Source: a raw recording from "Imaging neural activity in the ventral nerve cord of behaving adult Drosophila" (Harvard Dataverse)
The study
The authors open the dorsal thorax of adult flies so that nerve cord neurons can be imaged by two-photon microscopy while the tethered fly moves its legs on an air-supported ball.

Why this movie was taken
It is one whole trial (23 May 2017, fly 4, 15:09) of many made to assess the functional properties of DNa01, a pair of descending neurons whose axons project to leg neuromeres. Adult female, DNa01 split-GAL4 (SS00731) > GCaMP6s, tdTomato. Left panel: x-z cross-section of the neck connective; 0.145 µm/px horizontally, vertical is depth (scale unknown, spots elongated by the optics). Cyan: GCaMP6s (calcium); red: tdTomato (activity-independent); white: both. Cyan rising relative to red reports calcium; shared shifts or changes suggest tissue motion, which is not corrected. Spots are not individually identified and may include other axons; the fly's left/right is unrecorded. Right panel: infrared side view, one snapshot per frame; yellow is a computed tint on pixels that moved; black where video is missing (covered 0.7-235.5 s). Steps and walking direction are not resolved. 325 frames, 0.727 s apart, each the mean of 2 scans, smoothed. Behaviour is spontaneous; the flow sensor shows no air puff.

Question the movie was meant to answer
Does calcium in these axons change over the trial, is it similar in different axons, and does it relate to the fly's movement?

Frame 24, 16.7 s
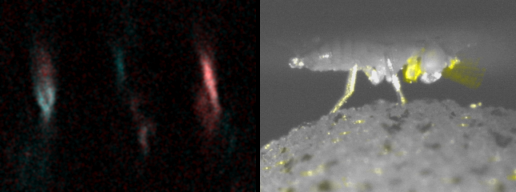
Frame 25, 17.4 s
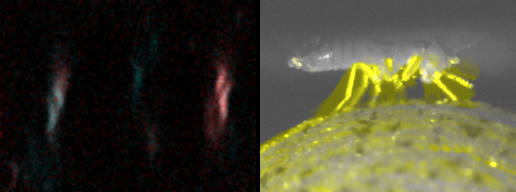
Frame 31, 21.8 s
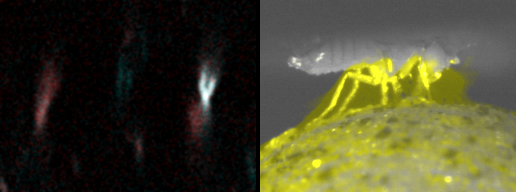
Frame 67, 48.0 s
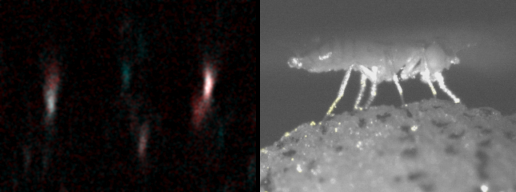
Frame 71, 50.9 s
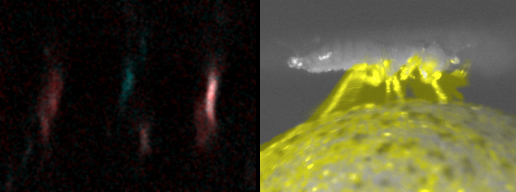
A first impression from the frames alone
A diffuse GCaMP6s-only haze appears below the opposite axon mainly in views where forelegs move and the fly otherwise stands. Seen: a faint GCaMP6s haze without matching tdTomato lies deep to the opposite axon at 16.7 s and persists at 17.4 s. It recurs at 134.5, 143.9 and 147.6 s, views with foreleg or head-region motion while the other legs mostly stand. It is weak or absent in most whole-leg movement views and in the quiet stands at 6.5 and 210.1 s. The notes never mention it. Inference: another GCaMP6s-expressing process, perhaps an off-target axon or neurite, may be active in foreleg rubbing or grooming when DNa01 is not. Alternative: the foreleg posture shifts the connective and brings out-of-focus GCaMP6s tissue into the section. The profiles are displaced the same way in several of these views, although a similar sideways shift at 46.5 and 120.7 s brings little haze.

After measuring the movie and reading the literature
A deep green haze accompanies lone foreleg movements
In one fly, a faint patch of calcium-sensor fluorescence deep beside a nerve-cord axon appeared in all four bouts of foreleg sweeping while the fly otherwise stood, but in neither of two other flies, and tissue sliding into view explains it at least as well as nerve activity.

What cannot be tested comes first: these data hold one optical section and no red label on the haze, so whether the structure brightens or slides into view cannot be settled. The association also failed to repeat in the two other flies available (0 of 3 movies).

Within this fly the observation is real. When the forelegs sweep while the other legs hold the ball still, a faint green patch appears deep and to one side, below the axon at the left of the panel. It averages 0.0194 in foreleg-only frames, against 0.0056 in quiet standing and 0.0055 in walking, with tdTomato flat. It appears in 4 of 4 sweeps, each peaking above every equal-length window elsewhere, but not in two small leg placements. It outlasts movement: it persists into walking after the first bout, and is strongest at 149.0 s, when the foreleg is already down.

Two lines of evidence conflict. For activity: simple displacement does not produce the patch. Of 46 frames shifted by 10 px or more away from foreleg bouts, none shows it, against 8 of 16 near them, and frames with matching red images lack it. For tissue moving through the plane: twice the patch fades to about a third in 0.73 s, where GCaMP6s should keep 64% and the fastest falls of the DNa01 axons keep 66-77%. Those falls were chosen after seeing the trace, dim signal is partly clipped, and one apparent fall (frame 188) is a patch that moved to the corner. The argument is therefore moderate, not decisive.

In other flies, 22, 36 and 20 foreleg-only frames show no rise, although an added haze of similar size would shift the mean to 3-8 SD. Sensitivity to single frames in fly 1 is poor. Fly 1 has a deep green-only patch, no brighter with foreleg movement. Depth coverage differs.

The source passages read treat the left and right DNa01 axons and do not mention the patch; figures were unavailable. The nearest opened result is PMC9605690, where head-grooming descending neurons lie ventrally, one prominent pair laterally. What would be new is only such a signal in the DNa01 driver.

The association stands for four bouts in one trial of one fly. Its cause is undecided: motion through the plane about 50%, off-target calcium about 30%. Grooming itself is not established from these snapshots.

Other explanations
1. Calcium in an off-target GCaMP6s process (about 30%). For: no tdTomato; 4 of 4 sweeps; rise one frame after onset (185 to 186-187); tail into walking while position varies; 0 of 46 large shifts elsewhere show it. Against: two falls faster than GCaMP6s, 0 of 2 other flies, diffuse 4-5 um body rather than an axon spot, maximum after the leg stopped.

2. Non-neural tissue, e.g. muscle with leaky GCaMP, or autofluorescent cuticle, gut or trachea (about 15%, by its own signal rather than motion). For: broad, diffuse, one-sided. Against: no direct evidence of identity; untested.

3. DNa01 blur or bleed-through (under 3%). Against: correlation with the axon ratios 0.01 and -0.19; nearby axon dim in 3 of 4 bouts (0.23-0.46), but bright (1.02) in frame 24.

4. Noise, display or chosen stills (about 2%). Against: all-frame trace, circular shifts and bout windows.

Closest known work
Nearest: PMC9605690 (passages opened): descending-neuron population imaging; head-grooming neurons lie mainly in the ventral connective, with two prominent pairs, one lateral and one medial-ventral. Same: deep, lateral, active with foreleg behaviour. Differs: broad driver, behaviour from 3D pose, paired discrete axons, motion corrected. Left as new: only a diffuse one-sided patch in the DNa01 driver, in one fly, if it is neural.

PMC10076225 (passages opened): ascending neurons tuned to foreleg behaviours (SS42740) or eye grooming (SS25469). Same: foreleg-related connective signals. Differs: sparse lines, discrete ROIs.

PMC6197219 (passages opened): source; grooming-related activity pan-neuronally, walking and turning in DNa01.

PMC6019073 (passages opened): lists SS00731 as targeting DNa01; no off-target account in the passages returned.

PMC4599031 (abstract only; not opened): antennal-grooming circuit with descending neurons; lead only.

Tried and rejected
Fixed ROI mean took in axons and edge profiles (e.g. frame 15); replaced by smoothed medians and tissue-registered medians. Position regression (5% of variance), displacement-matched controls (only 4 matches, 3 above control), red-image neighbours (poor raw matches for frames 186, 199, 202, 203, correlation 0.33-0.67) and all large shifts (0 of 46) did not reproduce the haze. Main-movie block scan did not pass its own threshold (5.7 SD): best block 5.5 SD at x=102, y=54, outside the haze, haze blocks 3.2-4.0. One registration call failed on a software option. Right-side counterpart: negligible. Direct tests not possible here: volume imaging, driver confocal, another trial of this fly, 30 fps video.

